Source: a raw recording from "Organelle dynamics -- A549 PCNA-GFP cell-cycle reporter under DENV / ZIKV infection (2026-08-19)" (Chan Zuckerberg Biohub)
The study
Live A549 human lung adenocarcinoma cells, endogenously tagged with PCNA-GFP, were left uninfected or infected with Dengue or Zika virus at MOI 5 (70,000 cells seeded per well) and imaged in 3D on the mantis label-free and light-sheet microscope.

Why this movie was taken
It is one of 25 fields of the uninfected control well; 25 fields each were also filmed for Dengue (B3) and Zika (B4). The field was not chosen for what it shows and may be uneventful. Left: PCNA-GFP fluorescence (white), a reporter of DNA replication foci and S phase. Right: label-free phase of the same field, one plane. There are 67 frames, 30 min apart, from 5 to 38 h after the other wells were infected; 0.227 µm per pixel. No virus was added here and no channel reports infection. Fluorescence is a projection that may not span the cells' whole depth, reduced in size, at gamma 0.55 and fixed contrast; the brightest parts can saturate. Bleaching, drift and focus are uncorrected. Fields of one well can overlap, so they are not independent replicates.

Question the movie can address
Without infection, how do the level and pattern of PCNA in individual nuclei, and the cells seen in phase, behave over this period?

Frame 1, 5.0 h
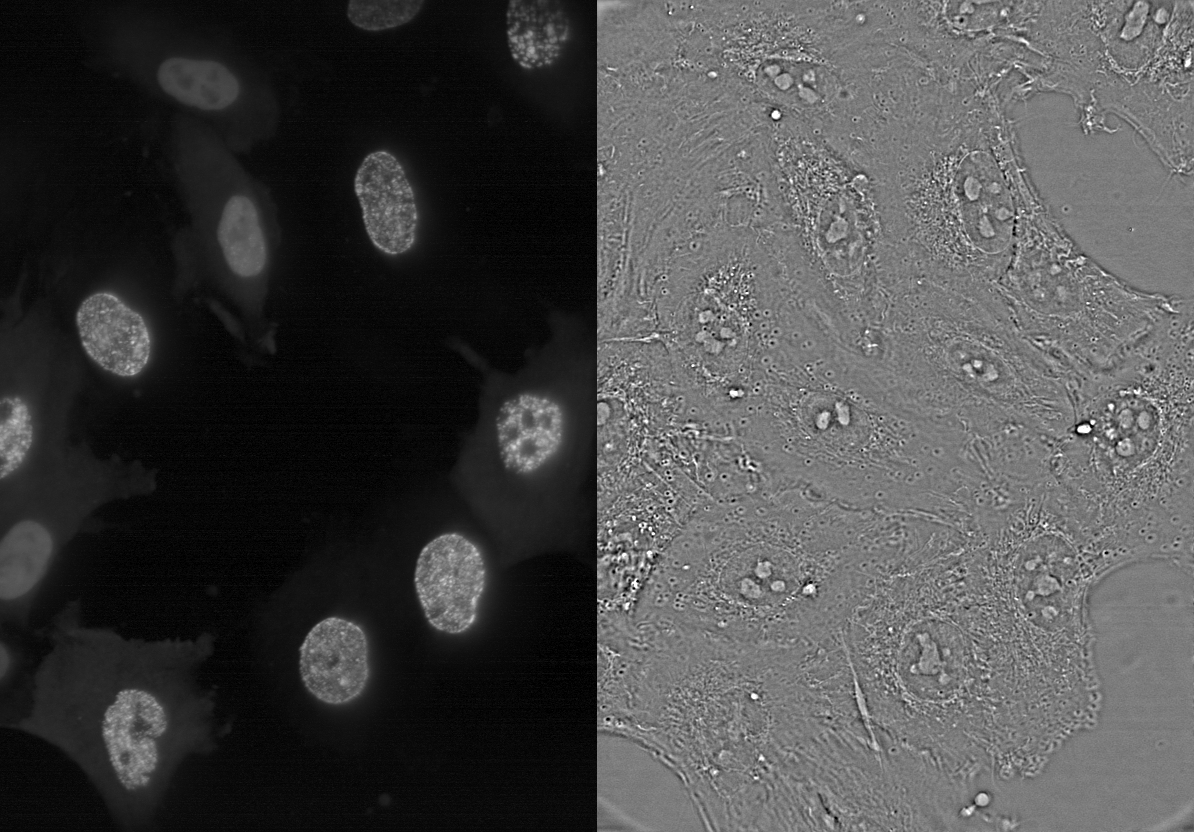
These A549 cells make PCNA, the sliding clamp that encircles DNA and holds polymerases at replication forks, here tagged at its own gene with GFP. In G1 and G2 most PCNA is mobile and fills the nucleus evenly. In S phase it loads onto clustered forks as foci, known from other work to shift from fine and scattered, through nuclear and nucleolar rims, to few and coarse [PMC3447815]. With no virus added, this well gives the baseline cycling against which Dengue and Zika effects can be judged.

The population is unsynchronised and rich in replicating cells: about eight nuclei carry foci. Several have fine speckles throughout with a brighter nuclear edge, suggesting early to mid S. Others have denser patches between dark nucleoli but no rim, which could be early S or later. The nucleus in the upper corner has coarse, separate foci, probably late S. Three clearly visible nuclei are dim and smooth, so in G1 or G2, which one frame cannot separate. Several cells with clear nucleoli in phase show almost no PCNA; they may be quiescent, untagged or expressing too little to detect.

The cells are spread flat, with granular cytoplasm around the nucleus and thin edges bordering open gaps, so they have room to migrate. None is clearly in mitosis.

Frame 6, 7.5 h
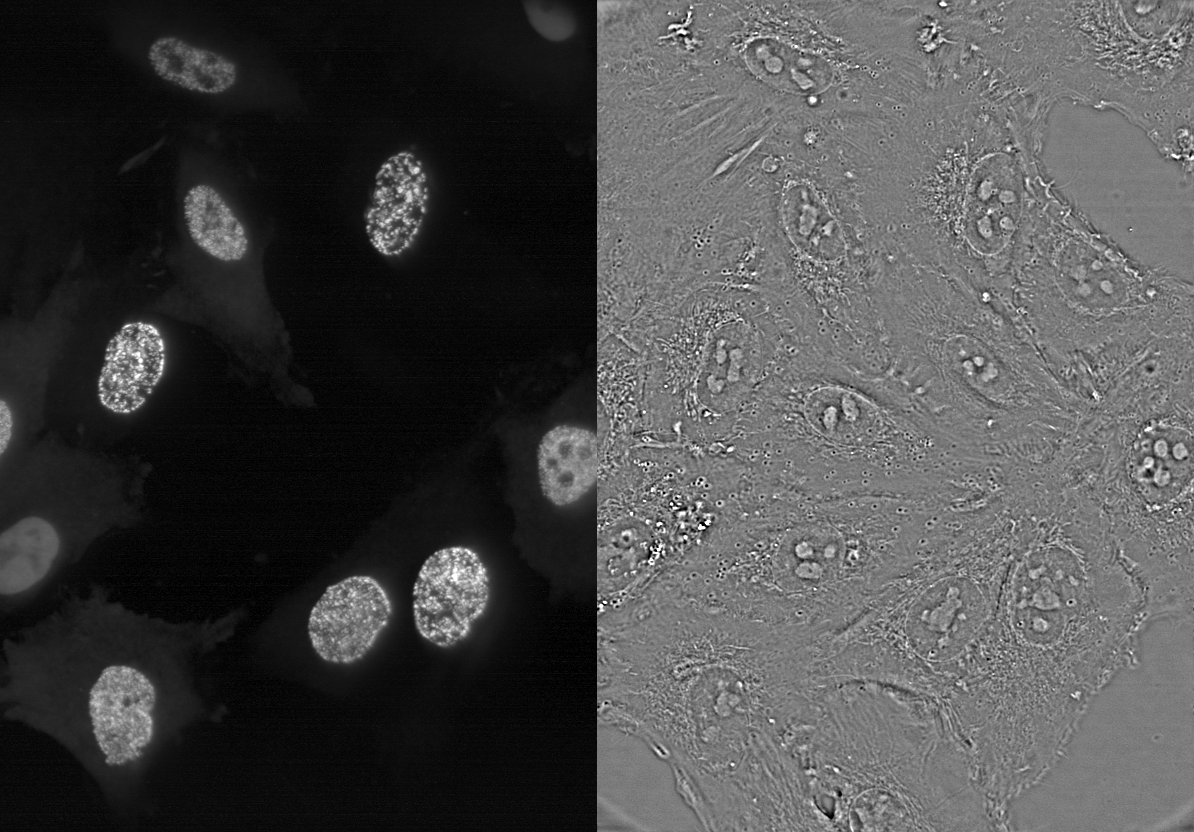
The cells are moving through S phase, and the field catches both entry and exit. Two of the smooth nuclei prove to have been in G1: the elongated one loads PCNA into foci by 5.5 h and the uppermost one by 6.5 h, each within one frame interval, as expected when many origins fire together. The nucleus in the upper corner does the reverse, losing coarse foci for an even signal between 5.5 and 6.0 h, probably because its last forks finished, PCNA was unloaded and it entered G2.

Three finely speckled nuclei become coarser and brighter at their foci, two with bright rims, consistent with replication shifting toward later-replicating, often peripheral chromatin. The neighbour of one stays finely speckled, so it lags.

Several nuclei with dense patches between dark nucleoli become finer, as the newly entered elongated nucleus does, so they are probably in early S. One smooth nucleus remains unchanged, and no mitosis is visible.

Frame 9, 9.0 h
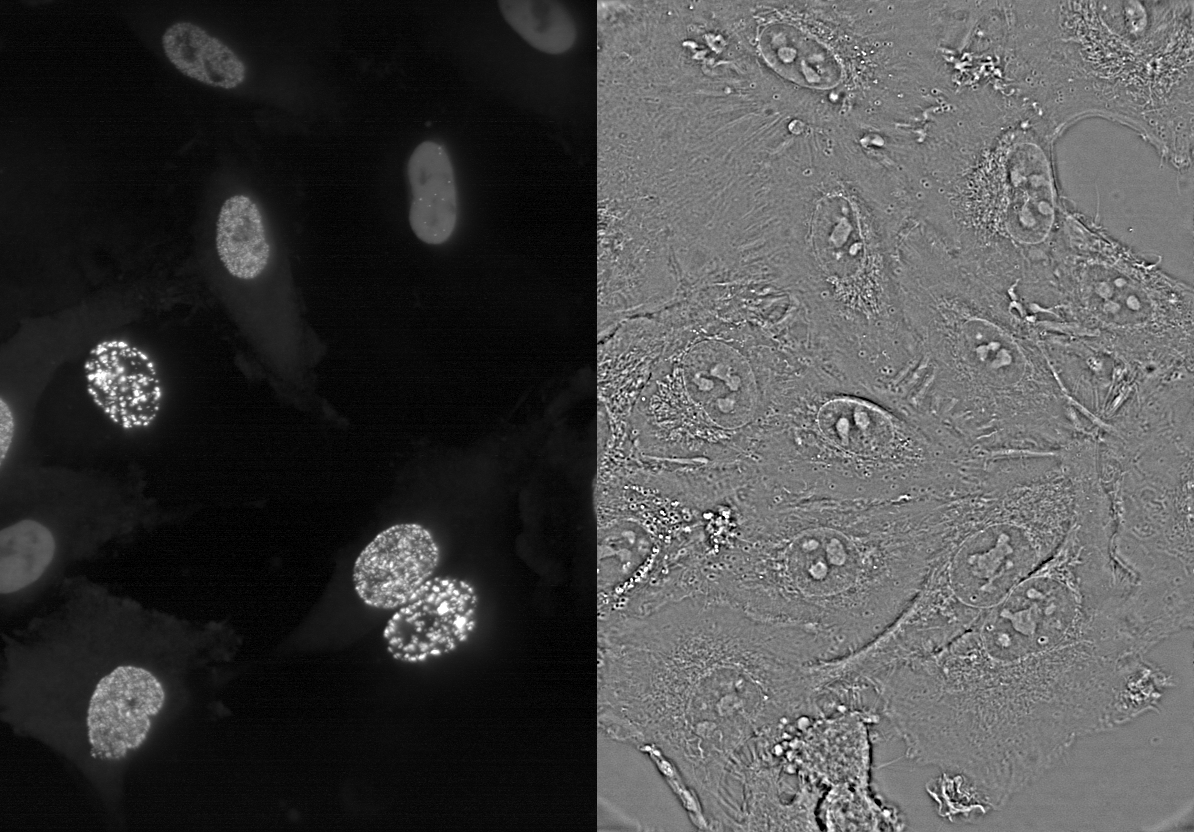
The S phase nuclei keep advancing, and one finishes. The nucleus beside the cell-free gap thins its coarse PCNA foci through 8.0 h, keeps only scattered spots at 8.5 h, and is almost even by 9.0 h with a few faint points. Its last forks probably terminate and PCNA is unloaded into the mobile pool, carrying it into G2; its outline and nucleoli persist in phase, so it has not entered mitosis. Loss of focus or bleaching is unlikely, since other nuclei brighten at their foci.

Two other nuclei replace dense speckles with fewer, larger clusters, as expected in late S. The less advanced partner of the adjacent pair coarsens with a bright rim, still lagging; the two nuclei now nearly touch as their cells move together. The upper fine-speckled nuclei change little, and the nucleus that finished S earlier stays even.

At the lower edge, a cell without detectable PCNA rounds up at 8.5 h with retraction fibres radiating from it. By 9.0 h it is pinched into a blebbing body and a second rounded one, so it is probably in cytokinesis.

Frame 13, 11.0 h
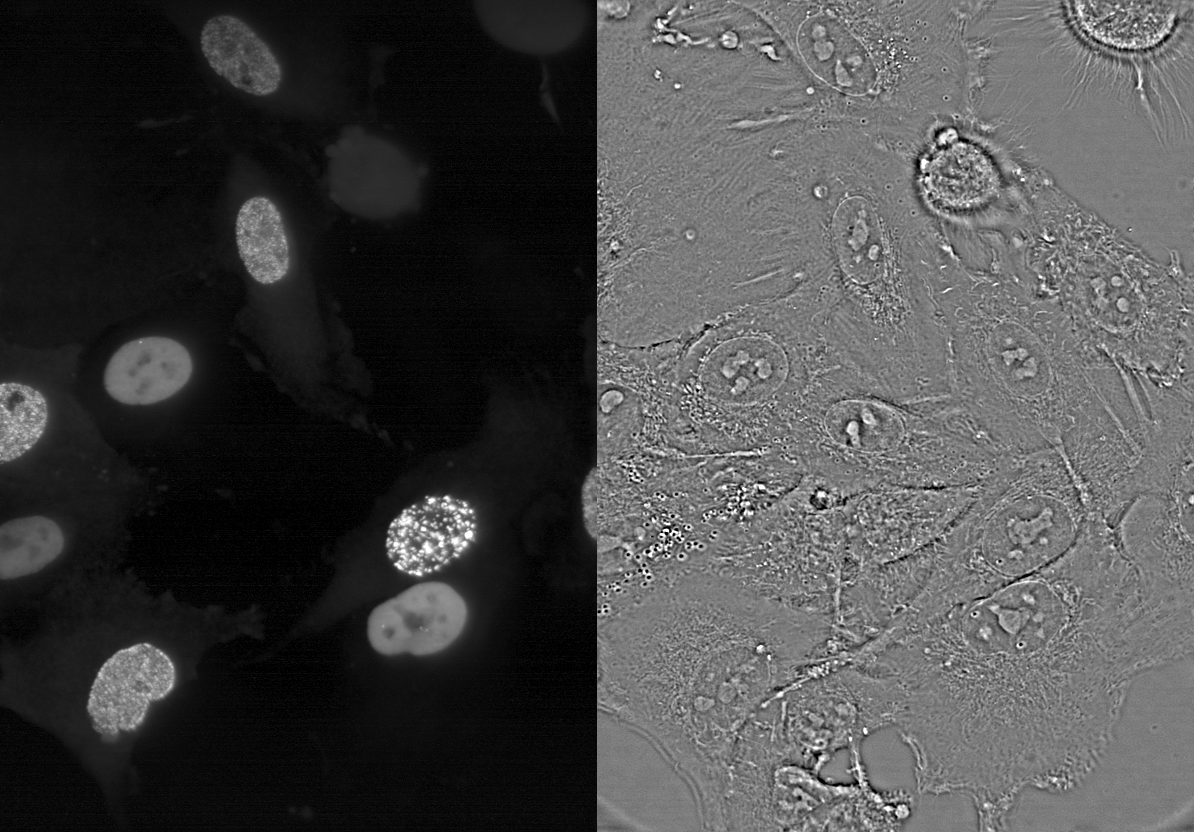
The population now links the end of S phase to mitosis. Two G2 nuclei keep evenly spread PCNA until 10.5 h; by 11.0 h both cells have rounded up, one with retraction fibres, and PCNA is dim and diffuse through the cell, as expected once the nuclear envelope breaks down. This supports the earlier G2 calls and gives about 2 h of G2 beside the gap but about 5 h in the upper corner cell.

Two late S nuclei finish replication quickly: coarse foci at 9.5 h become a few points in an even, brighter pool by 10.0 h, then almost vanish, probably through clamp unloading. The lagging partner only now reaches coarse clusters, while the upper nuclei stay finely speckled.

A central cell without detectable PCNA rounds at 10.5 h with a plate-like band, probably metaphase, so it is cycling rather than quiescent; its outcome is unclear. At the lower edge, the blebbing body from the dividing cell flattens and shows nucleoli by 10.5 h. Two rounded bodies lying side by side beneath it at 9.5 h flatten by 11.0 h, so a second cell probably divided there too.

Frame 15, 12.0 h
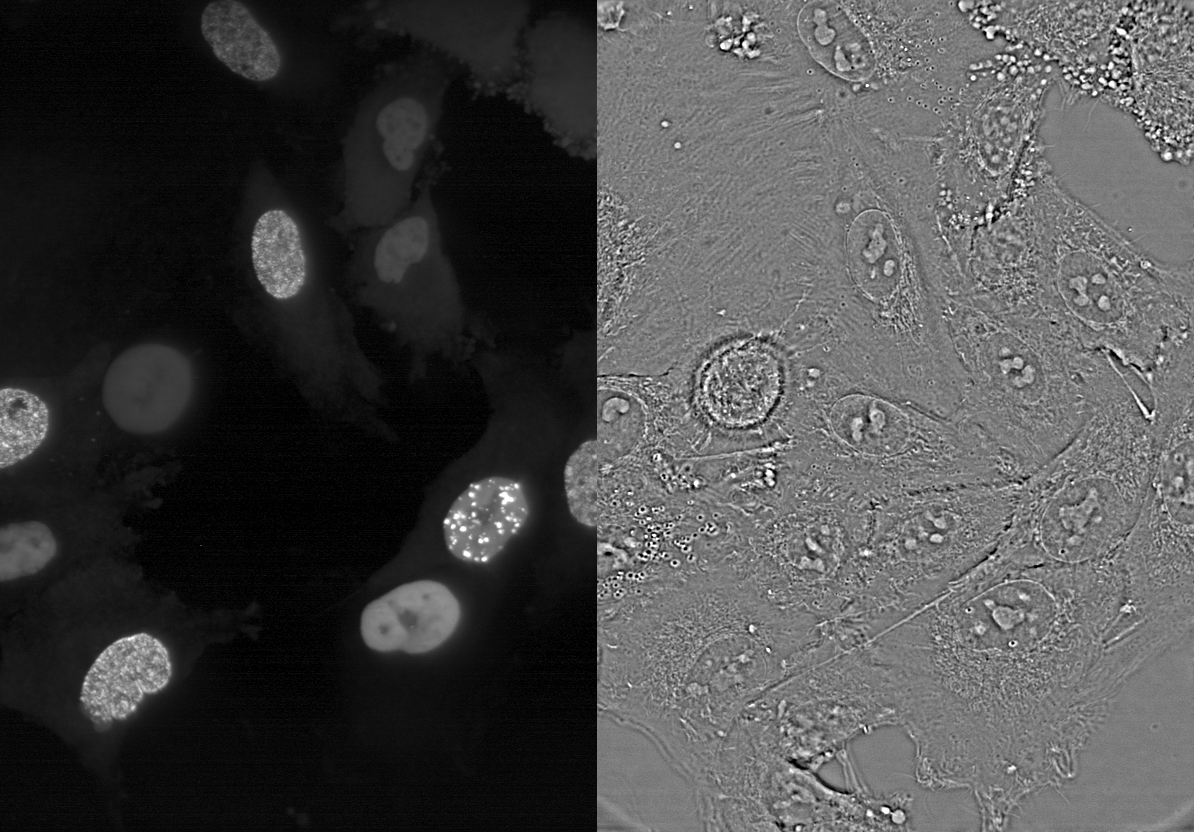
Mitosis now gives way to G1. The rounded cell beside the gap has divided by 11.5 h into two blebbing daughters. By 12.0 h they are separating and flattening, with nucleoli visible and smooth, dim PCNA higher in the nuclei than in the cytoplasm, so nuclear envelopes have probably re-formed and are re-importing it. The upper corner cell also appears to have split into two spreading cells. The central cell without detectable PCNA now has two adjacent nuclei, which settles its outcome and supports the metaphase reading.

One of the two nuclei that finished S near 10 h stays smooth at 11.5 h, then by 12.0 h its cell has rounded and PCNA has dimmed and spread through it. Its G2 lasted only about 2 h; the other remains in G2. That cell's lagging neighbour nears the end of S: its foci become fewer while an even pool appears between them, consistent with clamp unloading. The indented lower nucleus coarsens with a brighter rim, probably reaching mid S.

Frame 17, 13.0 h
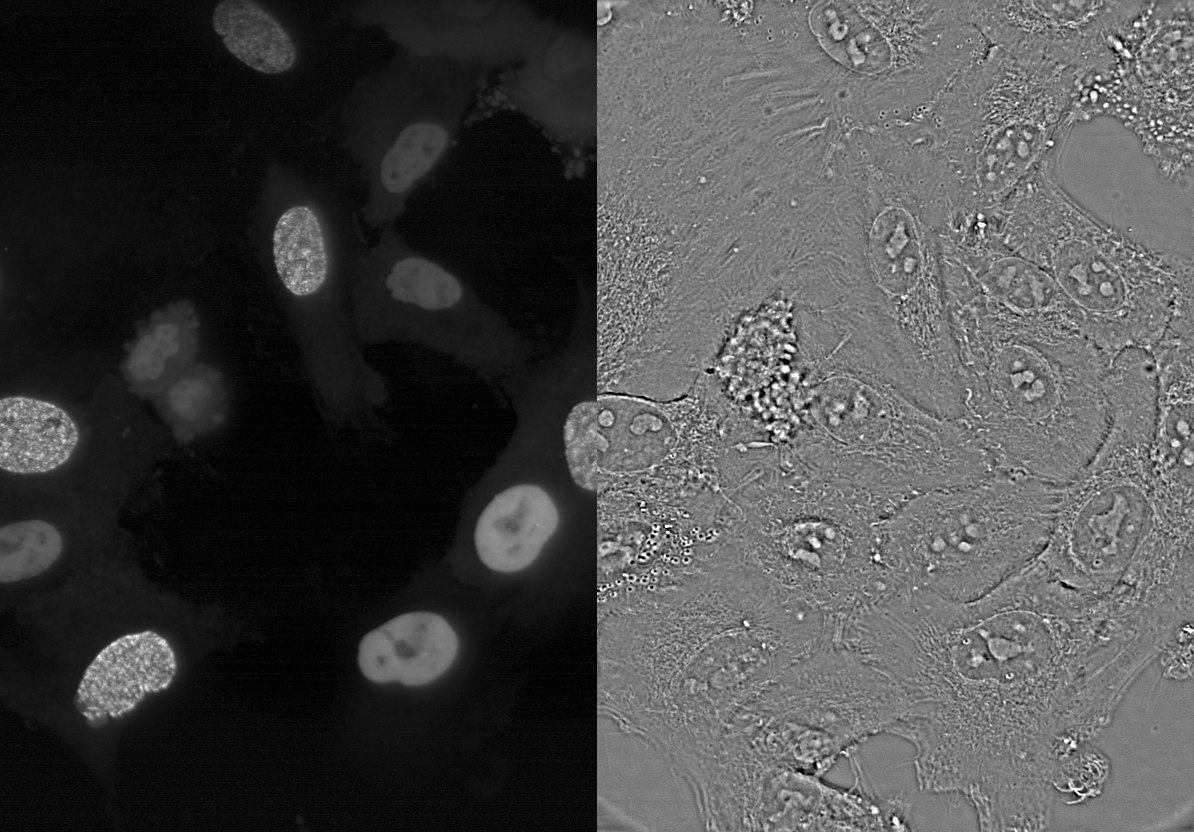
The neighbouring G2 cell's lagging partner finishes S phase abruptly. Its bright late foci at 12.0 h give way to an even PCNA pool with a few faint points by 12.5 h, and almost none remain at 13.0 h. The last clustered forks probably terminate together and release their clamps. The neighbour finished near 10 h and is still smooth, so its G2 has lasted about 3 h, longer than the roughly 2 h of the cell that rounded at 12.0 h.

That rounded cell divides by 12.5 h into two round daughters with diffuse PCNA. By 13.0 h they bleb vigorously and PCNA again concentrates in their nuclei, as expected when envelopes re-form and import resumes. The older daughters beside the gap flatten further, with sharper nucleus-to-cytoplasm contrast and no foci, consistent with early G1.

The elongated nucleus coarsens slightly, probably advancing through S, while the indented lower nucleus keeps its dense foci.

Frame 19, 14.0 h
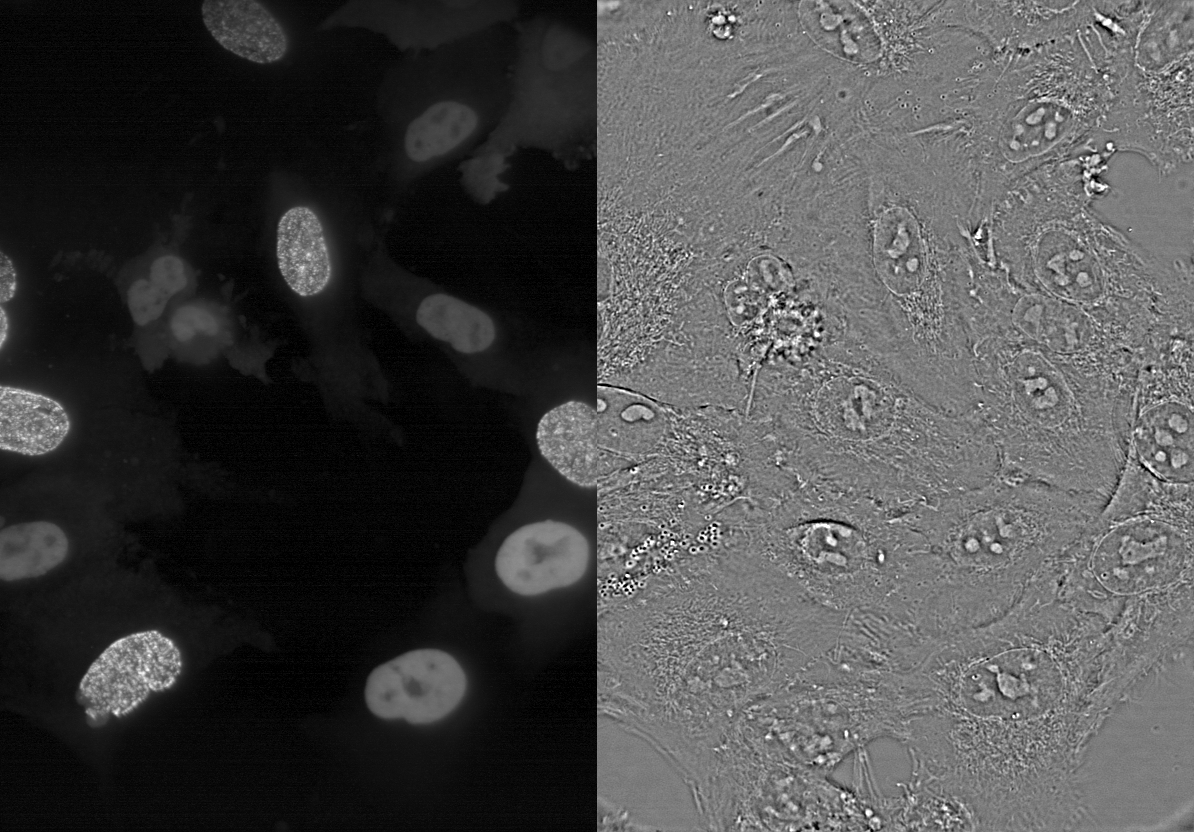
The newest daughters are rebuilding interphase cells, at unequal pace. About 1.5 h after division, PCNA sits more clearly in their nuclei, with dark nucleolar regions emerging as import continues. One sister has already flattened enough in phase to show its lobed nucleus and nucleoli, while the other is still covered in blebs but pushes out thin, ragged sheets. Blebbing is probably giving way to actin-driven spreading as mitotic cortical tension relaxes. The older daughters beside the gap still have smooth, dim nuclei about 2.5 h after division, so they remain in G1. A cell in the upper corner also extends a ruffled lamella into open space.

The two G2 neighbours lose their last faint points and stay bright and even, without rounding; the earlier finisher has now spent about 4 h in G2, so G2 length varies widely even without virus.

The indented lower nucleus gathers PCNA into brighter clusters and a stronger rim, supporting mid S. The elongated and uppermost nuclei keep their foci with little change.

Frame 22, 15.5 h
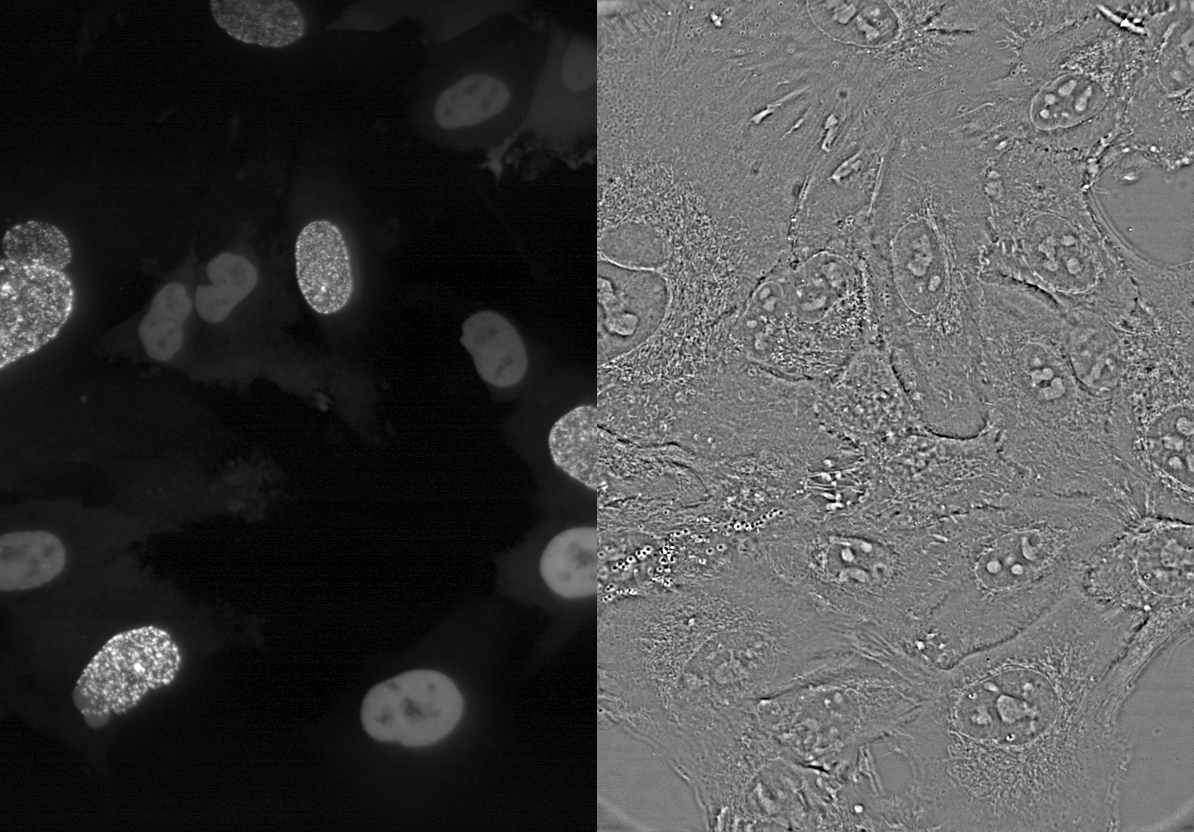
Another cell without detectable PCNA divides. This central cell pulls in its edges by 14.5 h, leaving thin retraction fibres, and at 15.0 h is a blebbing dumbbell with a nuclear mass in each half, as expected in cytokinesis. By 15.5 h granular, flattening cytoplasm occupies the site, and the daughter nuclei are briefly hard to resolve.

The newest PCNA-positive daughters now both look like early G1 cells. The slower sister stays rounded at 14.5 h but flattens by 15.0 h as blebs disappear, and the pair then separates, with smooth PCNA in lobed nuclei. The older daughters remain free of foci about 4 h after division.

The indented lower nucleus concentrates PCNA into fewer, brighter clusters, probably moving beyond mid S. One pole bulges into a small smooth lobe that lacks foci, perhaps a chromatin-poor nuclear bleb. The elongated nucleus gains a beaded rim. Two touching S phase nuclei enter at the side, seemingly within one cytoplasm, perhaps a binucleate cell. The two G2 neighbours still have not rounded; the earlier finisher has now spent about 5.5 h in G2.

